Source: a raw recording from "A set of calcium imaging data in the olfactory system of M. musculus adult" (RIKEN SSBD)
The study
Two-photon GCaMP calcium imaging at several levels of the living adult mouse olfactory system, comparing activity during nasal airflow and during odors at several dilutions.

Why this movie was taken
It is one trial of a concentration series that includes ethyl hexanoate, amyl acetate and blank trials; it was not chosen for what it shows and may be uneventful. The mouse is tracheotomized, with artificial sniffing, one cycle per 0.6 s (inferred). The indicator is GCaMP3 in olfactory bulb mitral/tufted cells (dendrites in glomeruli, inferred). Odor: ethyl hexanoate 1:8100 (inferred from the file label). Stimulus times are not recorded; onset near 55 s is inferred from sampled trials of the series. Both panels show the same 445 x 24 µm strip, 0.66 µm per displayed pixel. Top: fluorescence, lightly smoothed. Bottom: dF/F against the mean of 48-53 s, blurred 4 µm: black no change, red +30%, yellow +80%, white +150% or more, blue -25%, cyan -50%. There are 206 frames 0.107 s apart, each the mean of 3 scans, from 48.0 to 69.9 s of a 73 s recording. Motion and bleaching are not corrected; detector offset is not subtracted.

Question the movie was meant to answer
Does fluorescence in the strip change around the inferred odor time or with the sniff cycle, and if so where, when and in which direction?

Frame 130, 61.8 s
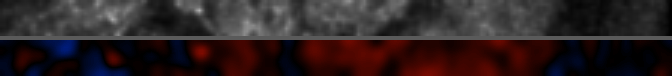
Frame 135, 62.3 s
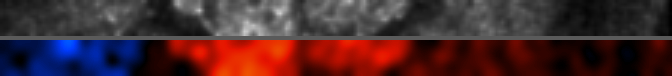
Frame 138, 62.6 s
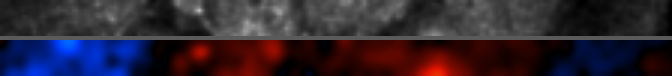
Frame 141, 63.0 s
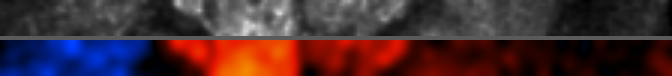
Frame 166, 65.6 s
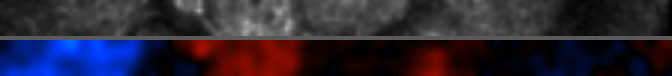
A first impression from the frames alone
After the probable odor offset, clean-air sniffs drive the neighbour harder, and the response builds over about four sniffs before fading. Seen: pre-odor swings are about 5-10%. After excitation drains at 61.5-61.8 s, the neighbour dips to about -6%, then fires once per 0.6 s. Peaks are about 33% (62.3 s), 42% (63.0 s), 45% (63.6 s) and 48% (64.1 s), waning to about 23% by 69.5 s. A blank trial has no such volleys and a 1:900 trial repeats them (notes). Inference: a single rebound should be largest first. A ramp and slow decay suggest inhibition lifting over seconds, raised tuft excitability, receptor sensitization to airflow, or lingering odor. Lingering odor is harder to square with the dip below baseline at 62.0 s and with the end glomerulus being silent.

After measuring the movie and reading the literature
Stronger sniff responses linger after the odor ends
After an odor stops, one smell-processing cluster in a mouse brain answers every sniff about twice as strongly as before the odor, but it is not settled whether the tissue has changed or traces of odor remain, and the apparent build-up over four sniffs can be explained in this movie by calcium signal piling up.

In a mouse whose nose is ventilated artificially, olfactory bulb glomeruli show small calcium swings with each sniff even without odor. The question is whether one glomerulus (G2) answers sniffs harder after ethyl hexanoate ends, and whether that answer builds up.

What cannot be tested comes first. There is no odor, flow or sniff record, no receptor imaging and no repeat trial. Clean air after 61 s is therefore an assumption, and the cause of anything seen afterwards is inferred.

The enlargement is real. After odor, 12 of 12 swings in G2 exceed the largest of 11 earlier ones, in each of four odor trials, against 0 of 12 in the one blank. The median ratio here is 1.85. Image motion is below 0.1 px, neighbouring regions go opposite ways, and frame averaging could shift a constant peak by less than a tenth.

The build-up is less secure. Peaks climb 33, 42, 46, 49%, but measured from each trough the rises fall 39, 33, 31, 29%. Calcium left from the last sniff, added to a drive that never grows, explains 90-93% of the variance for decays of 0.3-0.6 s. With a faster decay a modest growth remains. Falling rises occur in only one of four odor trials, and in both 1:900 trials the inferred drive does grow over about four sniffs. So growth is unnecessary in this movie, not refuted.

Two causes are level. One is an after-effect on the airflow response: in both ethyl hexanoate trials G1, strongly excited by the odor, then falls silent, and here G2 dips below baseline first. The other is leftover odor at a more sensitive glomerulus. At 1:900 a nearby spot stays active for seconds and G2 peaks later, and in the amyl acetate trials G2's timing against G3 leaves its earlier range in 12 of 12 blocks. The same timing test is uninformative for ethyl hexanoate, because the lag also drifts in the blank.

The nearest paper opened describes inverted activity after odor in mitral/tufted glomeruli. G1 fits it, G3 fits briefly, and G2, excited both during and after odor, does not. A comparable artificial-inhalation study put small post-odor transients down to incomplete clearance. The likely source paper was not found and the first afterimage paper could not be opened, so absence from print is not shown.

This is a sniff-resolved case of known post-odor activity in one glomerulus of one mouse. Odor measurement at the nose, a pump-stop test and repeats would decide it.

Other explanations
(b) Residual odor in line or nose, at a glomerulus more sensitive than G1: about 40% here, and the leading account for the 2 amyl acetate trials. For: in those, post-odor G2-G3 lag leaves its clean-air range in 12 of 12 two-sniff blocks (pre 33-53, post -12 to 7; pre 11-19, post -16 to 5), though G3's own timing could have moved. At ethyl hexanoate 1:900 a spot beside G3 stays at 81-98% until about 65 s and 41% near 69 s, and G2's second maximum comes later (35% at 66-67 s) than at 1:8100 (49% at 64 s), as washout predicts. PMC6597857 attributes small post-odor transients to incomplete clearance. Against, here: dip and silent G1.
(c) Inhibition lifting over about four sniffs: about 12% as the main cause of the ramp in this movie, higher in the two 1:900 trials where drive seems to rise. Delayed washout of odor-evoked suppression would look the same.
(d) Valve or flow change: about 6%. The blank does step at about 55-61.5 s in G1 and the spot, so something changes without odor, but its G2 swings after 62 s stay at ratio 0.91.
(e) Motion, bleaching, frame sampling, scaling: under 2%.

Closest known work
Nearest opened: PMC13066794, mouse mitral/tufted glomerular dendrites, two-photon; OFF responses anticorrelated with ON responses, lasting tens of seconds, odor timing checked by photoionization detector. Same: excited G1 depressed afterwards; suppressed G3 briefly rebounds. Differs: awake; no controlled-sniff resolution in passages read. Left as new, if it is not residual odor: a glomerulus excited by odor whose sniff-by-sniff clean-air response is then enlarged (one glomerulus, 4 trials).
PMC6597857 (opened by keyword): artificial inhalation, mitral/tufted imaging; post-odor transients ascribed to incomplete clearance; not analysed as a finding.
PMC3578271 (opened by keyword): OFF cells among juxtaglomerular neurons to isoamyl acetate; not sniff-locked.
PMC6397952 (opened by keyword): mitral/tufted responses to concentration decrements across sniffs; not post-odor clean air.
PMC5719977 (opened by keyword): adaptation to background odor; no matching after-response in passages returned.
PMC8059884 (opened by keyword): some glutamate signals return slowly after offset; no airflow gain.
PMC12506969 and PMC7335155, opened by keyword: airflow sensing; receptor antagonism; no after-response found.
Not openable: PMC3761593 (Patterson 2013 odor afterimage), PMC6596515 (Wu 2017 airflow). Either could contain this.

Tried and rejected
Corrected after the recheck: my earlier view that drive is plainly largest first was too strong. It holds for raw rises in 1 of 4 odor trials and depends on the decay assumed. The first-reader's build-up cannot be called refuted, only unnecessary in this movie.
Also dropped: the claim that G3 stays enlarged here (2 of 12 windows) and the use of the ethyl hexanoate lag as evidence against residual odor.
Not possible: dose regression (two doses per odor, one trial each, doses given in file order so confounded with time); comparing absolute phase between trials (no sniff trace).
Against my reading: lingering activity elsewhere in the 1:900 trial, the shifted lag in amyl acetate, rising drive in both 1:900 trials, and a step in the blank.
Could processing have made it? Single strip, no projection. Three-scan averaging gives 5.6 frames per sniff and moves a constant volley's peak by under 10%, far below the doubling or the 33-to-49% climb. The strip is 24 µm tall and cuts glomeruli. The excerpt has only 6.6 s before and 8 s after, so return to baseline is unseen. A motion script and a fit crashed and were rerun.

